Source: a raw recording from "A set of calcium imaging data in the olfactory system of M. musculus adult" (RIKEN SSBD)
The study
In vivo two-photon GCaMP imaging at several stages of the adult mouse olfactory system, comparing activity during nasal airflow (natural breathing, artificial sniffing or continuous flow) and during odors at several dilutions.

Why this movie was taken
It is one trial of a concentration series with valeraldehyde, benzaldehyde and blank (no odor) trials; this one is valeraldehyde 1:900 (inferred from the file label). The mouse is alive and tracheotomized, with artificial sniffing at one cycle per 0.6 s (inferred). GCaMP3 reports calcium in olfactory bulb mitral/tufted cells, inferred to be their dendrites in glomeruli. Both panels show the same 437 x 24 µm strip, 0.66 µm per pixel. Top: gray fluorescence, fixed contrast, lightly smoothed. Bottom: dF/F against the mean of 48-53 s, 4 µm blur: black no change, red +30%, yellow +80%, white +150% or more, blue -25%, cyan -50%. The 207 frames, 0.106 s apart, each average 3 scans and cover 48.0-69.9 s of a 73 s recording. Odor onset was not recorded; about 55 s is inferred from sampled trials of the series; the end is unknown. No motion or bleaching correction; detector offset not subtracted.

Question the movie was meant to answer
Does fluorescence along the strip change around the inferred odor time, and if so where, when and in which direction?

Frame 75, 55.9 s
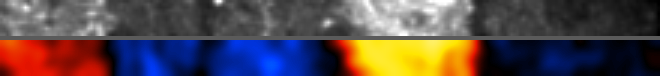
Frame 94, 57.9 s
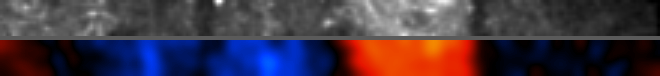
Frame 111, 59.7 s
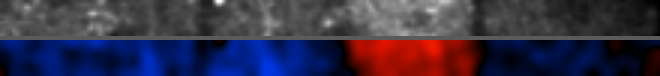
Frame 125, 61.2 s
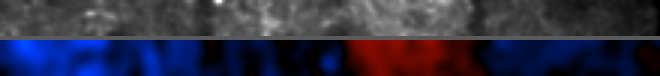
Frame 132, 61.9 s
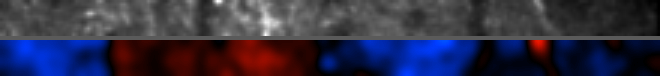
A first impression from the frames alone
The response weakens by losing its sustained level, while each sniff's burst hardly shrinks. Taking the lows and peaks in the notes, the lows fall from about 50% to 39, 30, 21 and 12% by 60.3 s. The peak-to-low step stays near 25-30% throughout (80 over 50, 66 over 39, 55 over 30, 46 over 21, 40 over 12, 37 over 12). The lows then continue down through baseline to 15% below by 61.9 s. Inference: the decline need not mean weaker input per sniff. A slow downward process may start during the odor, be masked by the bursts, and appear as the undershoot once they stop. Candidates are growing inhibition, afterhyperpolarization, fading of odor retained between sniffs, or loss of persistent tuft depolarization. GCaMP3 nonlinearity may distort this, because equal steps at different levels need not mean equal calcium.

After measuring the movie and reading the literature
Fading smell response: sustained level falls more than bursts
In one smell-processing spot of one mouse, the average glow during an odor faded more than the sniff-by-sniff bursts in all four odor trials, but it did not behave like one slow process running on past the odor, and the cause cannot be separated from ordinary adaptation seen through an uncalibrated calcium sensor.

What could not be tested comes first: the indicator has no calibration here, each condition has one trial, and all counts are from one glomerulus in one mouse. Nothing below measures input, inhibition or membrane potential.

During several seconds of odor this glomerulus fades. The first reader proposed that the sustained level is lost while each sniff's burst hardly shrinks, and that one slow downward process may run on as the undershoot.

The numbers are real. Peaks fall from 83 to 39% and lows from 51 to 13% over nine sniffs. The burst falls from about 35 to 25% in the first five sniffs and then stays there. Two methods agree that the mean falls more than the burst in 4 of 4 odor trials; the blank shows no decline. Three-scan averaging and sparse sampling do not create this, nor does movement. The near-constancy is not general: two weaker responses lose about 45% of the burst.

The continuous slow process is contradicted. It gives the worst of five kinetic fits in 4 of 4 trials, and synthetic traces show the key comparison can go either way. The trace breaks by 13-30% at odor end in 4 of 4, although part of that is expected once bursts stop.

A separate sustained drive that fades and ends with the odor is not contradicted. Constant bursts on such a drive beat adapting bursts alone in 3 of 4 trials by small margins and lose clearly in one. A mixture, with both parts adapting, is best or tied in 4 of 4, and I take it as most likely.

My first account, ordinary adaptation on top of the airflow rhythm present before odor, fared less well under further tests. The non-adapting burst it needs matches the pre-odor rhythm in 1 of 4 trials, and the excess burst does not track the mean in the two stronger responses when measured without extrema. The airflow rhythm also nearly vanishes after odor in the main movie.

Indicator nonlinearity limits every version. A moderate ceiling turns the main movie into a roughly proportional fall, while an expansive indicator makes the burst constant.

The record does not report this and the source paper could not be read. The nearest opened paper, PMC8059884, already describes inhalation-locked and tonic components with adaptation that varies by odor and concentration; PMC4672005 describes sniff-by-sniff adaptation. What remains new is a set of step-versus-mean numbers for one glomerulus: a new case of a known kind, of modest interest.

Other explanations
(a) One slow downward process continuing from odor into undershoot: worst fit in 4 of 4. About 7%.
(b) Constant bursts after an initial drop, with a separate fading sustained drive (persistent depolarization, retained odor, spillover) that stops at offset: preferred over adapting bursts alone in 3 of 4, by small margins; clearly worse in benzaldehyde 1:8100. About 20%.
(c) Indicator compression hiding a larger fall in the main movie: with a Hill 1 indicator and ceilings of dF/F 1.2 to 3, step and mean above a -30% floor fall about alike or the step falls more (0.24/0.33, 0.34/0.40, 0.45/0.47, 0.56/0.52). Without a ceiling only the main movie departs clearly (0.76/0.61; others 0.78/0.78, 0.57/0.64, 0.54/0.52). An expansive Hill 2.5 indicator without a ceiling gives 1.03/0.82 (all). The floor is assumed, so these show sensitivity, not a measurement. About 15% as the main cause.
(d) Adapting bursts plus indicator decay alone, fixed floor: explains 98-99% of variance but see the evidence against. About 10%.
(e) Motion, bleaching, airflow valve: no shift; the blank rises after 61.3 s. About 3%. The dark right strip dims by 12% after odor in the main movie (0.879 of baseline); this is unexplained and counts slightly for a slow shared drop.

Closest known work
Nearest: PMC8059884 (opened in passages): glutamate and calcium signals on mitral/tufted dendrites over repeated inhalations. Same: inhalation-locked transients and tonic components, with adaptation that varies by odor and concentration. Differs: other sensors, peak-based index; in the passages read no comparison of step and lows, no link to an undershoot. Left as new: only the step-versus-mean numbers for this glomerulus.
PMC4672005 (opened in passages): awake spike responses adapt over sniffs and resemble lower concentration; no slow baseline in passages read.
PMC4585128 (opened in passages; abstract start): habituation after 30 s odor, title attributes it to reduced peripheral input; GCaMP2 wide-field.
PMC7378796 (opened in passages): baseline sniff-locked calcium without odor.
PMC6597857 (opened in passages): single-inhalation dynamics; suggests long excitation may shape tonic excitability across inhalations.
PMC3610170 and PMC8275716, opened in passages: no matching analysis seen.

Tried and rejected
First colour decode had wrong anchors, replaced. My first reading, adaptation on a fixed airflow rhythm, was weakened by the tests in a check and is no longer claimed. Left glomerulus as second case: under benzaldehyde peaks near 100% and steps of 3-15% at first that grow to about 30% as the level falls; extrema at onset unreliable, compatible with a ceiling or continuous firing. Step-on-mean slopes are positive in 4 of 4 but wide in two (0.03-0.34; 0.01-0.76). Not runnable here: indicator calibration, repeats of the same dilution, longer odors, whole-cell recording, other mice.

